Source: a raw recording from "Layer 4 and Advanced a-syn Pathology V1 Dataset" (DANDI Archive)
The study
The authors inject alpha-synuclein preformed fibrils, which seed Lewy-like aggregates, into mouse primary visual cortex (V1) and image neuronal calcium there in vivo, in layer 4 (3-6 months later) and at an advanced stage of pathology.

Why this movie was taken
One of many runs following neuronal activity after injection; not chosen for its content, so it may be uneventful. Live Scnn1a-Cre:GCaMP8s mouse, 5 months after injection; fibrils or control is not stated. Spontaneous run, no visual stimulus listed. Two-photon imaging of GCaMP8s, mainly in layer 4 excitatory neurons; it brightens when they fire and does not label aggregates. Left: fluorescence, fixed contrast. Right: same field, dF/F above each pixel's 30th percentile in this clip, 0% (black) to +89% (white); fine speckle is noise, embossed edges are tissue motion. Excerpt of 59.6 s (raw frames 2112-2711 of 3000, 10 Hz), 4 averaged per frame, so 0.4 s per frame; brief events are blurred. Smoothed, reduced to 320 px, rigidly aligned (shifts up to 6 px); bleaching not corrected. Scale unknown; view may be rotated or mirrored.

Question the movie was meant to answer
Which cells change in fluorescence during the minute, when and how strongly, and do they change together or separately?

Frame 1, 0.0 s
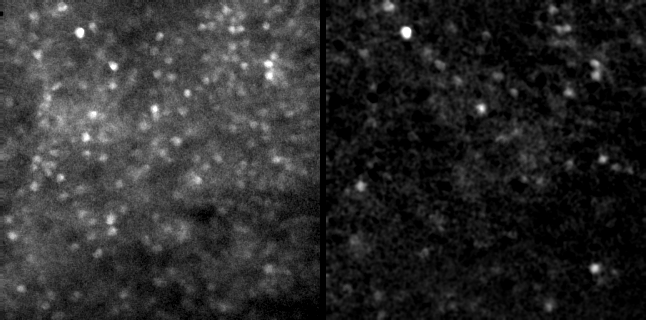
Layer 4 excitatory neurons of mouse V1, the main cortical targets of visual thalamic input, fill this field as scattered round somata in a haze of labelled neuropil. When such a cell spikes, voltage-gated channels admit calcium, which binds GCaMP8s and brightens it; in other preparations the signal rises within tens of milliseconds and decays over hundreds, so each 0.4 s frame pools a cell's recent spikes. With no stimulus listed, firing should come from recurrent cortical activity, ongoing thalamic input and shifts in arousal. Seeded alpha-synuclein could alter this activity by disturbing synapses or excitability, but this animal's treatment is not stated and aggregates are unlabelled, so no cell here can be called diseased.

At this moment the network is sparsely active. Dozens of somata are visible, yet only about ten stand clearly above their own baseline: one very strongly, a few others well, including a touching pair that is elevated together. Several cells with bright resting fluorescence show almost no dF/F, so their brightness probably reflects high expression or steady calcium rather than a current burst. Faint, diffuse patches among the somata may be weak neuropil activity. The active cells are scattered among quiet neighbours, but one frame cannot show whether they fire together.

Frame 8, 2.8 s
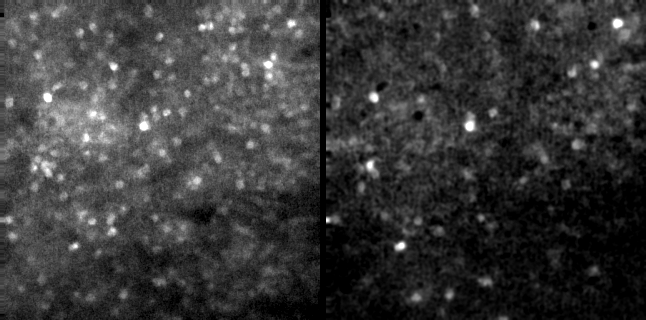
The active set turns over within three seconds, with neurons handing off activity rather than firing as one group. The neuron that was strongest at the start falls close to baseline over about two seconds while its soma stays visible, so its burst probably ended and calcium was pumped out. Two central cells rise together by 0.8 s, then fade. A left-side cell and an upper-right cell are high by 1.6-2.0 s and stay high, which suggests repeated spiking. Another central cell climbs from 2.0 to 2.8 s, and a lower-left soma jumps only at 2.8 s. The touching pair peaks around 1.6 s, but by 2.8 s one member has faded more than the other, so their coupling is partial.

From 1.6 s the haze between cells also lifts, mainly in the upper field, possibly from shared neuropil input or an arousal shift. Tissue moves then too, and some somata dim below baseline, so a focus change could contribute to this and to weaker cell changes.

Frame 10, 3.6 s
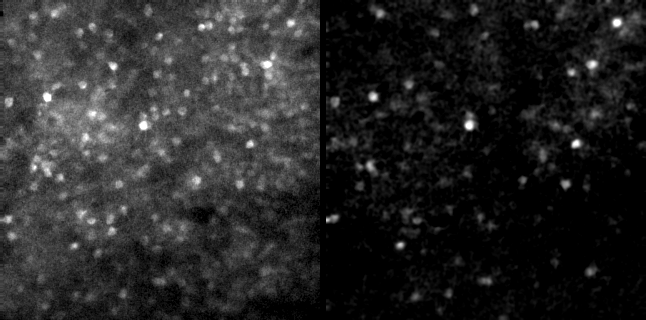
The shared haze between neurons falls back toward baseline over 0.8 s while individual cells follow their own courses, so the diffuse signal and the somatic firing separate here. The central neuron and the upper-right neuron stay strongly elevated as the haze drops, which fits continued spiking in those cells rather than a field-wide brightening. The lower-left soma that jumped at 2.8 s is already fading, as after a short burst, and one cell in the left cluster dims too. On the right, one neuron climbs steadily through 3.2 s to a strong signal, and another below it brightens by 3.2 s and holds, so recruitment is staggered, perhaps by different recurrent or thalamic inputs.

The haze drop may reflect waning common neuropil input. However, a few quiet somata reappear in fluorescence without rising above baseline, which strengthens the earlier suspicion that a focus shift contributed and is now reversing.

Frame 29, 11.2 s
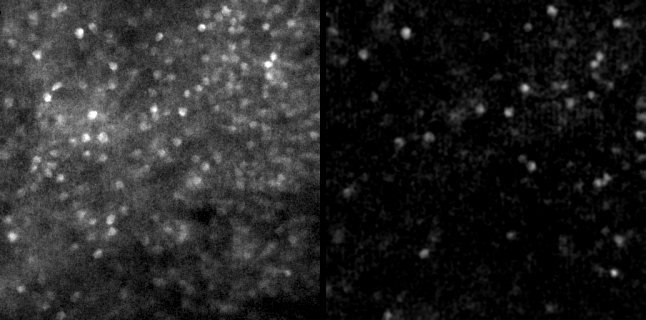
Within a second or so, the network replaces several of its strongest cells, and then a new set fires in overlapping bouts rather than one synchronous burst. By 4.8 s the central neuron and the right-hand neuron that climbed late have nearly returned to baseline, so their spiking probably stopped and calcium was cleared. The upper-right neuron is an exception: it is at its strongest around 2.8-4.0 s and declines only slowly through 11.2 s, so it probably spikes repeatedly for about ten seconds. An upper-left neuron comes on by 4.4-4.8 s, peaks around 6-7 s and is still elevated at 11.2 s, again suggesting prolonged firing, whereas a lower-left corner cell is back down by 7.2 s. A small change of tissue depth near 4.0-4.4 s could add to the first exchange, but not to the bouts that follow.

Two neighbouring central neurons overlap only partly: one is strong by 6.0 s, the other joins at 7.2 s, then they fade unevenly. In the upper-right cluster, several adjacent cells and their neuropil rise at 6.0-7.2 s, possibly through shared local input, before one cell dominates at 8.8 s. That cell was also active at 3.6 s, so it fires in repeated bouts. By 11.2 s the neuropil signal has dropped and most active cells are only moderately elevated.

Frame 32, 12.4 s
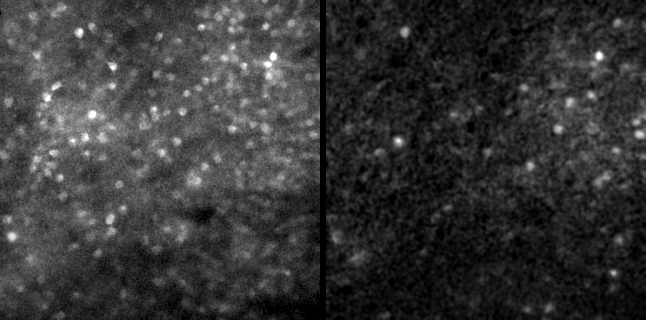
The network shifts from a quiet lull into a new shared upswing, and the active set changes with it. At 11.6 s the neuropil is at its lowest and several cells from the previous bout are still modestly elevated. The haze then lifts through 12.0 and 12.4 s across most of the field, most clearly on the right. Two central neurons fade as it does so, as do another just above them and a lower-left soma, so their spiking has probably waned.

Against that decline, one member of an adjacent upper-right pair climbs to the strongest signal while its partner weakens. On the left, one of two neighbours likewise brightens as the other drops to baseline. A right-central neuron appears at 12.0 s and strengthens, alongside cells near the right edge. These opposite changes in neighbours argue for cell-specific firing on top of a common rise. The tissue stays sharp and in register throughout, so the diffuse rise is probably neuropil activity, driven by shared input or arousal; in layer 2/3 of V1, neuropil signals are coherent over at least 200 µm, more so than those of the cells themselves (PMC5519560).

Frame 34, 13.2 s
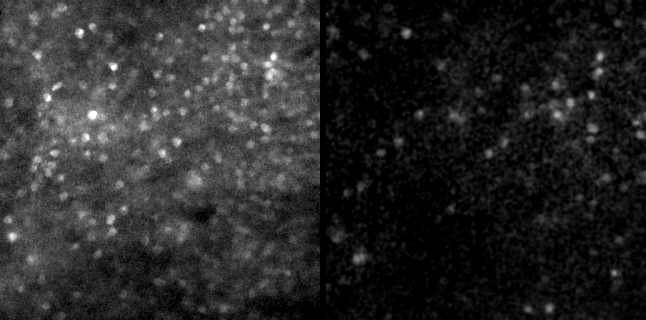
The common upswing ends within 0.8 s, and firing passes to other neurons, often close neighbours of those going quiet. The neuropil haze drops across most of the field by 13.2 s, so the shared drive was probably brief. The dominant upper-right neuron fades steadily while a cell just below it rises, and the left-hand neuron falls from strong to weak, as expected if spiking stopped and calcium was cleared. In the right-central group, one soma fades as another directly above it strengthens through 12.8 and 13.2 s. Two more neighbours brighten together nearby, as do two adjacent central cells, perhaps through common local input. A lower-left soma peaks near 12.8 s and stays elevated.

Some fading somata almost merge with the surrounding neuropil, as resting cells with little bound calcium do. The tissue is steady here, equally sharp and in register from frame to frame, so the exchange between neighbours reflects cell-specific firing rather than a change of depth.

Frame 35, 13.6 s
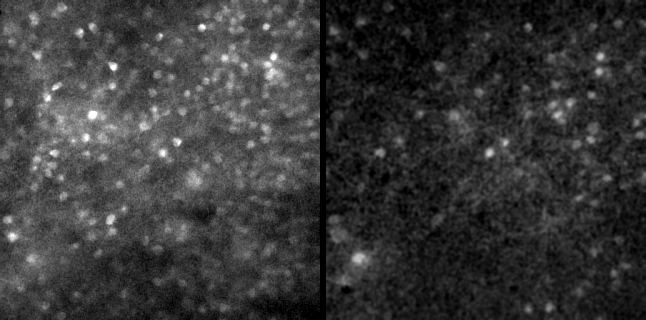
The neuropil signal rebounds within 0.4 s, lifting most of the field, including lower regions that were at baseline at 13.2 s, while only some neurons gain with it. The lower-left soma strengthens again, with a diffuse halo that may be its own processes or nearby neuropil, so it probably fired again rather than simply decaying from its earlier peak. The two adjacent central cells also rise together, more than their surroundings, which fits continued spiking under shared local input.

Other cells go the opposite way: the upper-left neuron falls nearly to baseline, the right-central group weakens, and one of two left neighbours dims as the other brightens slightly.

The quick return of the haze weakens the earlier reading that a brief shared drive had ended. Cell outlines stay as sharp and in register as before, so the lift is probably neuropil activity and not movement. The few spots that dip below baseline coincide mostly with somata that are active at other moments, so they are probably cells that have gone quiet.

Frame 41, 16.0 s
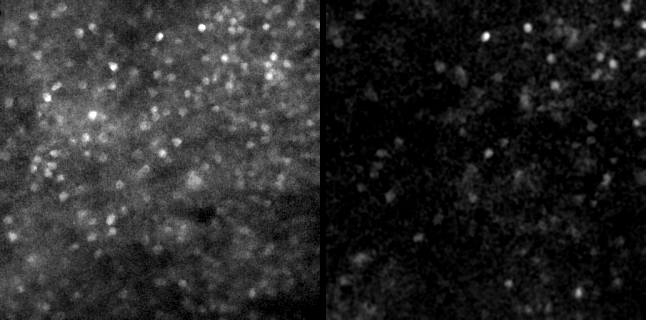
The shared signal that rebounded at 13.6 s lasts about two seconds, while individual neurons start and stop on their own schedules beneath it. One neuron near the top and one at lower right both brighten by 14.0 s and stay elevated to 16.0 s, which suggests sustained or repeated spiking. A second upper neuron is faint at 15.2 s, jumps by 15.6 s and remains strong, so it joins late with a sharp burst. In the upper-right cluster, one cell gains by 16.0 s as a neighbour weakens.

The lower-left soma fades gradually. Of the two central cells, one peaks at 14.0 s while its partner wanes, which weakens the earlier idea that shared input drives both.

Between 15.6 and 16.0 s the neuropil drops across nearly the whole field while the tissue stays sharp and in register, so common input or arousal probably fell. The upper neurons stay bright through it, so their signal is not simply surrounding haze.

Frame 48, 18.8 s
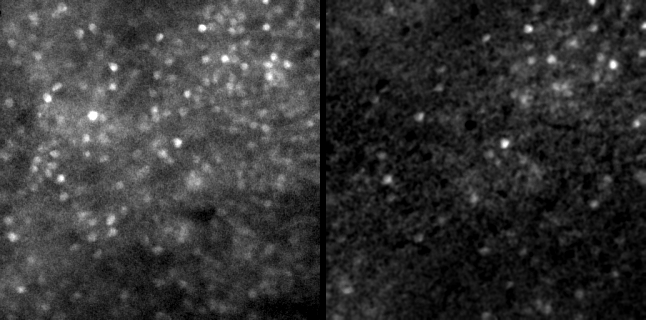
Activity passes to a central neuron, which starts a sustained bout as its close neighbour goes quiet. It is faint at 16.0 s, clearly rises by 16.4 s, is strong from 16.8 s and still high at 18.8 s. Because GCaMP8s decays within hundreds of milliseconds in other preparations, two seconds of high signal implies repeated spiking, not one brief burst.

Other neurons keep separate schedules. The late-joining upper neuron fades over about two seconds while the other upper neuron persists, and the lower-right cell is weak by 16.8 s. A left-side soma appears at 18.0 s, peaks at 18.4 s and is already falling at 18.8 s, like a short burst. An upper-right neuron strengthens again at 18.4 s, with hazy local neuropil rising around its cluster, possibly from shared local input.

The field-wide haze swings by up to a tenth within a second while cell outlines stay sharp and in register, so fluctuating common input or arousal explains most of these swings better than focus does. Only at 18.8 s do slight blur and dips below baseline suggest that movement adds to the haze.

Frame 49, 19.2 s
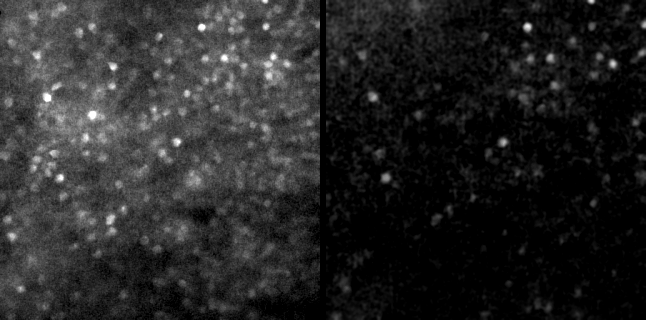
The shared signal between neurons collapses within 0.4 s, while the cells in sustained bouts keep most of theirs. By 19.2 s the neuropil is near baseline across the lower and right field, with a faint remnant at upper left. The central neuron and the dominant upper-right neuron dim only partly, so part of their loss is probably the missing haze, with perhaps slower spiking. The persistent upper neuron barely changes, which fits continued firing.

In the upper-right cluster, a diffuse patch gives way to one distinct soma, so the local glow was at least partly out-of-focus or neuropil signal. On the left, one soma fades toward baseline while another, at baseline at 18.8 s, becomes moderately elevated, possibly a new burst.

That newcomer and several left somata also sharpen in fluorescence as the slight blur of 18.8 s clears, so returning focus could produce part of its rise and of the haze loss. Waning common input could produce the rest, since GCaMP8s unbinds calcium fast enough for such a drop.

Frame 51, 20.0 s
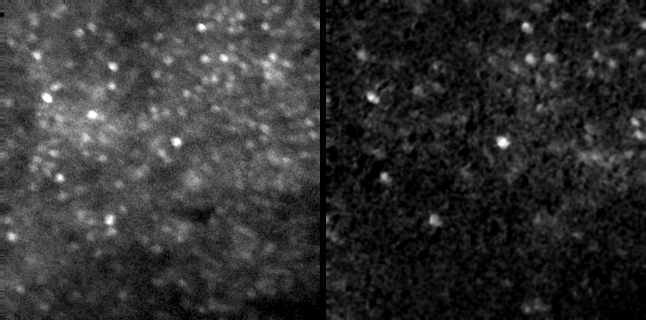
The central neuron re-enters strong firing as the dominant upper-right neuron winds down. The central soma climbs through 19.6 s to one of the strongest signals at 20.0 s. It also brightens in fluorescence while many somata blur, so renewed spiking is a better explanation than focus, and its dip at 19.2 s was a pause or slowing within the bout. The upper-right cell fades over the same 0.8 s, as calcium clearance after reduced spiking would produce, though blur may add to its loss.

Two neighbours at the right edge are distinct by 19.6 s and stay elevated together, possibly through shared input. A lower-left soma also strengthens at 19.6 s and holds. The brightened left soma is less certain, because embossed edges beside it at 20.0 s indicate movement.

The neuropil haze returns, with a diffuse band at right that could be local axons and dendrites. Scattered dips below baseline and blurred somata again implicate movement in the wider lift.

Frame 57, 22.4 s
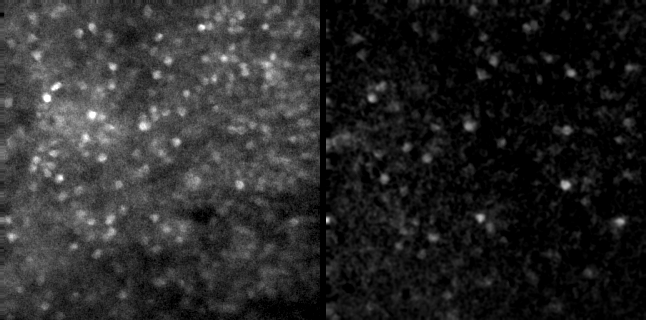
The central neuron winds down its bout while firing passes to other cells in a staggered sequence. It stays strong to 20.4 s, then declines over about two seconds. That is slower than GCaMP8s alone usually decays, so its spiking probably tapered rather than stopped abruptly. A close neighbour brightens at 21.6 s and holds, and a right-central neuron emerges then too and climbs to the strongest signal in the field at 22.4 s, as sustained or accelerating firing would produce.

On the left, the soma I doubted at 20.0 s stays elevated after the embossed edges vanish, which supports real activity. Its neighbour joins by 20.8 s, and both fade after 21.2 s, possibly from shared input. A soma below them peaks briefly at 20.4 s. At the right edge, a third cell joins the earlier two and outlasts them.

The neuropil signal wanes, especially on the right, while many somata sharpen and show weak dF/F. Returning focus could explain much of that, but not the right-central neuron's strong climb.

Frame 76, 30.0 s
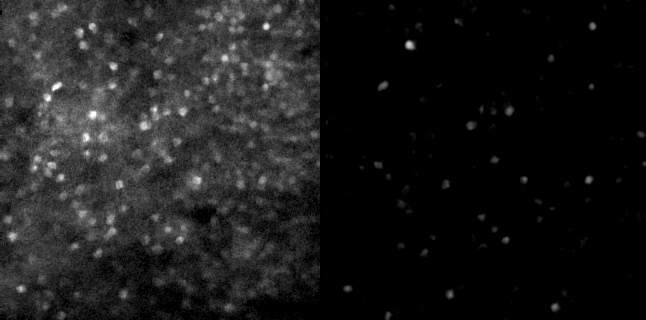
The network fires in a short shared bout, falls nearly silent, returns with its largest set of strongly active cells so far, and quietens again. At 22.8-23.2 s about a dozen neurons are strong together, led by the right-central neuron and a lower-left corner cell. The field-wide signal then falls by about a quarter to its lowest level yet at 24.4 s, and only the fading right-central neuron stands out. The tissue stays sharp and in register, so cells and neuropil probably lost a common drive. So uniform a drop could also include blood-volume changes, which alter two-photon brightness in mouse cortex without any calcium change (PMC12119086).

Two central neurons and a lower-central one are rising by 24.8 s. From 25.6 to 29.2 s, 11 to 18 somata at a time stand well above their surroundings, mostly in the central and right parts of the field, along with a strong upper-left neuron from 26.0 s. Many stay high throughout, which suggests repeated spiking. They still peak separately: a row of three lower-central somata is clearest at 27.6 s, as is one right-hand cell. My earlier emphasis on handoffs therefore needs loosening, because part of the population can also be active together, perhaps through recurrent excitation or arousal.

By 29.6-30.0 s the neuropil has again fallen below baseline and most cells have weakened, yet somata remain sharp, so waning shared input is plausible. The upper-left neuron stays strong, so its firing probably continues.

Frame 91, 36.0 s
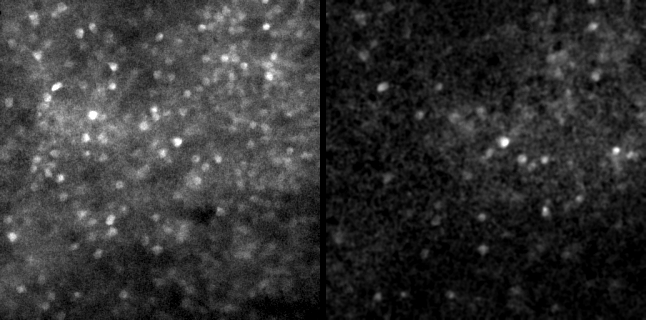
The network comes out of its trough into a second, smaller bout, falls nearly silent, then recruits a new set of neurons. The field-wide signal stays low to 30.8 s and rebounds at 31.2 s. Two neighbouring upper-right neurons are up by 31.2 s, stay strong from 32.0 to 34.0 s and fade by 35.2 s. Their shared course suggests repeated spiking under common input. Others join on their own schedules: a top-edge cell is strong at 32.0-32.8 s, an upper neuron and a left-edge soma are bright at 32.8 s, a lower-central cell stays up from 31.6 to 34.4 s, and a right-central cell peaks at 34.0 s. The upper-left neuron keeps a moderate signal to 31.6 s and then fades, so its firing outlasted the broad co-activation by about two seconds.

By 35.2 s no soma stands strongly above its surroundings, although the neuropil is back at its usual level; spiking here is sparse even without a dip in the shared signal. At 35.6 s a central neuron jumps to the strongest signal, and by 36.0 s a few nearby cells and a right-edge soma join it. The neuropil rises too, most in the central and upper-right field, which fits renewed local input.

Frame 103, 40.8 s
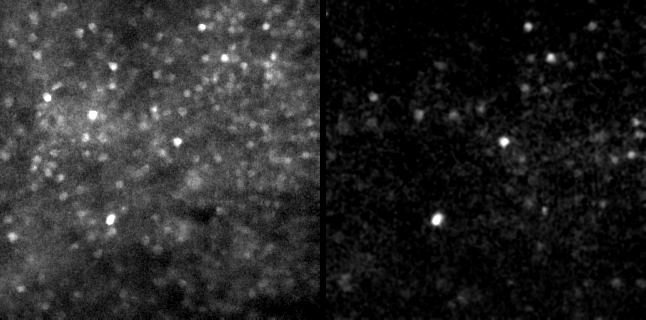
The network eases into a partial lull and then restarts with a small, widely spaced set of neurons. The central neuron that jumped at 35.6 s eases by 38.4 s but remains the strongest cell in the field, so it probably slows without stopping. By 38.8 s it is back at the top of the display, and a distant lower-left soma goes from near baseline at 38.4 s through a half-way level to equal it at 39.2 s. Two upper-right neurons also rise around then. Their near-coincidence could reflect shared input or arousal, but 0.4 s frames cannot show that they spiked together.

The central and lower-left neurons stay strong at 40.8 s, after the haze has fallen again, which implies repeated spiking rather than a focus-driven lift. By contrast, a right-edge group peaks together near 39.2 s and weakens, and the central cells beside the surging neuron fade. In the upper left, one soma dims early while its close neighbour brightens from 39.2 s, so even adjacent cells keep separate schedules.

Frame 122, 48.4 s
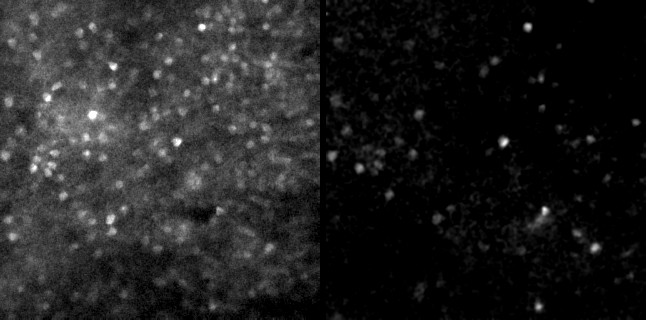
Firing stays sparse and shifts gradually toward the left cluster and lower right, with the two leading neurons running down on separate courses. The central neuron weakens from 42.0 s to faint at 47.2-48.0 s, then is strong again at 48.4 s, so it probably paused and began a new bout. The lower-left soma weakens at 42.8 s, recovers unevenly to the top of the display by 45.6 s and is weak at 48.4 s, as expected from renewed spiking that then ends. The two cells that surged almost together at 39.2 s therefore do not stay coupled.

A top neuron stays elevated throughout, while its upper-right companion fades by 42.0 s. In the left cluster, different members lead at 42.0 s and at 46.0-47.2 s. One lower-right soma builds from 46.4 s to a peak at 48.0 s, when a bottom-edge neuron also switches on; another returns at 48.4 s with a diffuse patch beside it, possibly its dendrites or local neuropil.

The haze is high at 42.0-43.6 s, then drops and rebounds within a second several times, with low points at 44.0, 45.2-45.6, 46.4, 47.2 and 48.4 s. The central neuron restarts at 48.4 s just as the haze falls by a tenth, so strong firing does not need a field-wide upswing.

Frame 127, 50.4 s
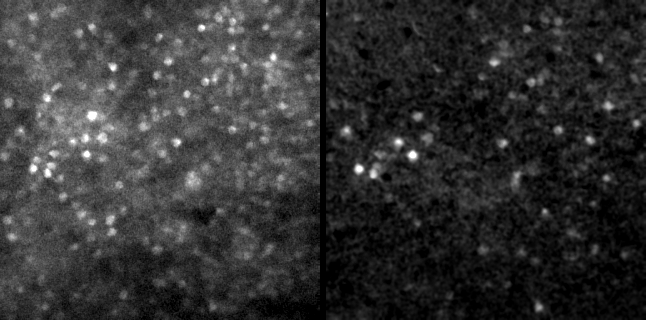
Neighbouring neurons in the left cluster switch on together, making this one of the clearer local co-activations of the minute. Between 48.8 and 49.2 s one cluster soma jumps to the strongest signal in the field, the left member that was already active strengthens, and a cell further left appears. Two touching somata are clearer by 49.6 s, and another neighbour builds until 50.4 s. The neuropil is below baseline as this starts, so a field-wide lift cannot explain it; shared local input or recurrent excitation probably can. The two leaders stay strong for over a second, which implies repeated spiking.

Elsewhere, neurons follow separate courses. The central neuron drops to a moderate level at 49.2 s and holds it to 50.4 s, so it probably fires on at a lower rate. The long-active top neuron and the lower-right soma fade, whereas a bottom-edge neuron stays active. A lower-left soma flares only at 48.8 s, like a brief burst.

The haze jumps across the field at 50.4 s, with dips below baseline and embossed edges, so movement probably contributes.

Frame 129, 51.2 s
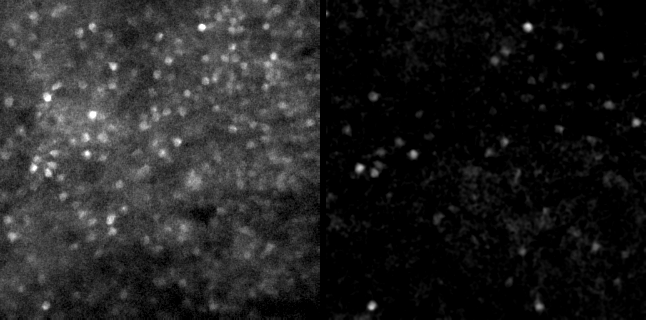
The left cluster's shared bout runs down, with its members fading at different rates, while new bouts begin far from it. The cluster's upper soma weakens at 50.8 s and is nearly gone at 51.2 s, and its rightward leader declines in steps. The left leader stays clearly elevated at 51.2 s, so it is probably still spiking or slowing later. They started nearly together but fade separately, which suggests that shared input recruits these cells while each cell's own inputs and excitability set how long it fires.

A top neuron climbs from weak to the strongest signal in the field by 51.2 s, and a lower-left corner soma switches on at 50.8 s and holds. A soma above the left cluster emerges more gradually. All three stand out after the haze has collapsed, favouring real spiking.

That collapse takes only 0.4 s, yet the tissue stays equally sharp and in register across it, so the shared neuropil signal itself probably fell, as common input or arousal waned. Patchy neuropil signal remains in the centre and lower right.

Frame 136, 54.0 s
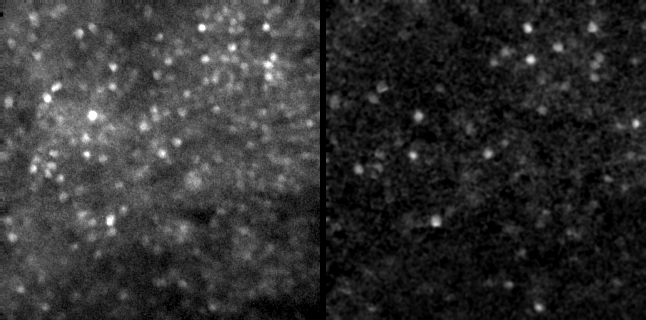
The network spreads from the left cluster to staggered firing in the centre and then upper right. The lower-left corner soma is nearly gone by 52.0 s, so what I called a hold was a burst of about a second. The left cluster's two leaders regain strength at 51.6 s and stay moderately active for a second or two more, so their bout had dipped without ending; its upper soma briefly brightens again at 52.0 s. A bottom-edge neuron is the strongest cell at 51.6 s and a right-edge neuron stays active throughout, as repeated spiking would produce.

Two neighbouring central neurons swap leadership: one becomes strong by 52.8 s and stays so while the other remains weaker, so their firing differs despite possibly overlapping inputs. A left-central neuron jumps at 53.2 s and remains elevated. These onsets come while the neuropil is low, favouring real spiking.

At 53.6-54.0 s several upper-right neurons come on in succession and a lower-left soma surges, as the haze rises field-wide. Common input or arousal could contribute, but blurring suggests movement too. The strong new cells also brighten well above their surroundings in fluorescence, so haze alone cannot explain them.

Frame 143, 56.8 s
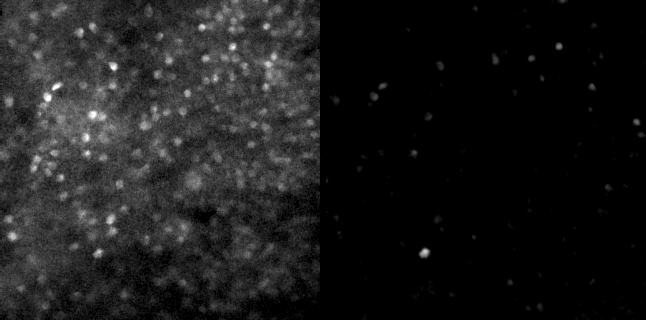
Firing passes through a staggered series of bouts, and the network then drops to one of its quietest states. The lower-left soma and two upper-right neurons come through the embossed movement at 54.4 s and stay strong to 55.2 s, which supports real repeated spiking; all three weaken by 56.0 s. The left-central neuron is already fading at 54.8 s, so its bout lasted little more than a second.

An adjacent upper-left pair climbs together from 54.8 s and peaks at 56.0 s, one member more strongly, possibly through shared input scaled by each cell's excitability. A soma just below the fading lower-left cell goes from faint at 56.0 s to the strongest signal at 56.4 s and holds, so its firing does not need a common upswing.

By 56.8 s the neuropil lies about a tenth below baseline everywhere and only a few somata keep any clear dF/F, although they stay sharp. Waning network input may contribute. The fine texture of the tissue also changes here more than at any other moment, so a small shift in depth probably lowers the signal too, exaggerating the other cells' fading. Bleaching is an unlikely cause, because a similar dip at 24.4 s reversed within about a second.

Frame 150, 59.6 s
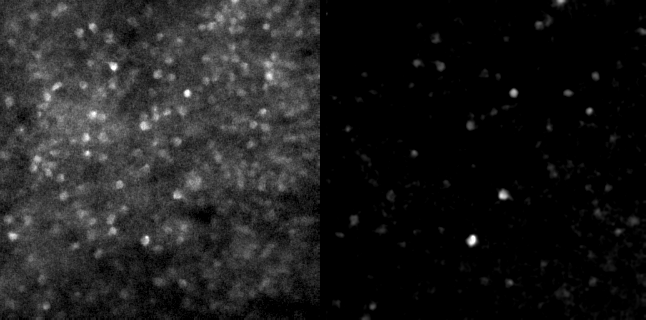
The network climbs out of its silence through staggered bouts in a small new set of neurons. The field-wide signal bottoms out at 57.2 s. The lower-left soma fades from then and is nearly gone by 58.4 s, as calcium clearance after a burst would produce. Another soma in the lower field flares only around 57.6 s. A lower-central neuron, faint at 57.6 s, climbs to the strongest signal by 58.8 s and holds to 59.6 s, which implies repeated spiking. Its climb comes after the depth change at 56.8 s, so a new plane does not explain it.

Two central neurons rise with it from 58.4 s, possibly through shared input or arousal, but one stays strong while the other soon declines. A third jumps only at 59.6 s, when the neuropil is low, so its firing needs no common upswing.

The haze recovers only partly, to a peak at 58.8 s still a little below its usual level, and drops again by 59.2 s. So quick a rise and fall fits waxing and waning input, with the altered depth perhaps keeping the whole signal low. To the end, partial co-activation accompanies cell-specific firing.

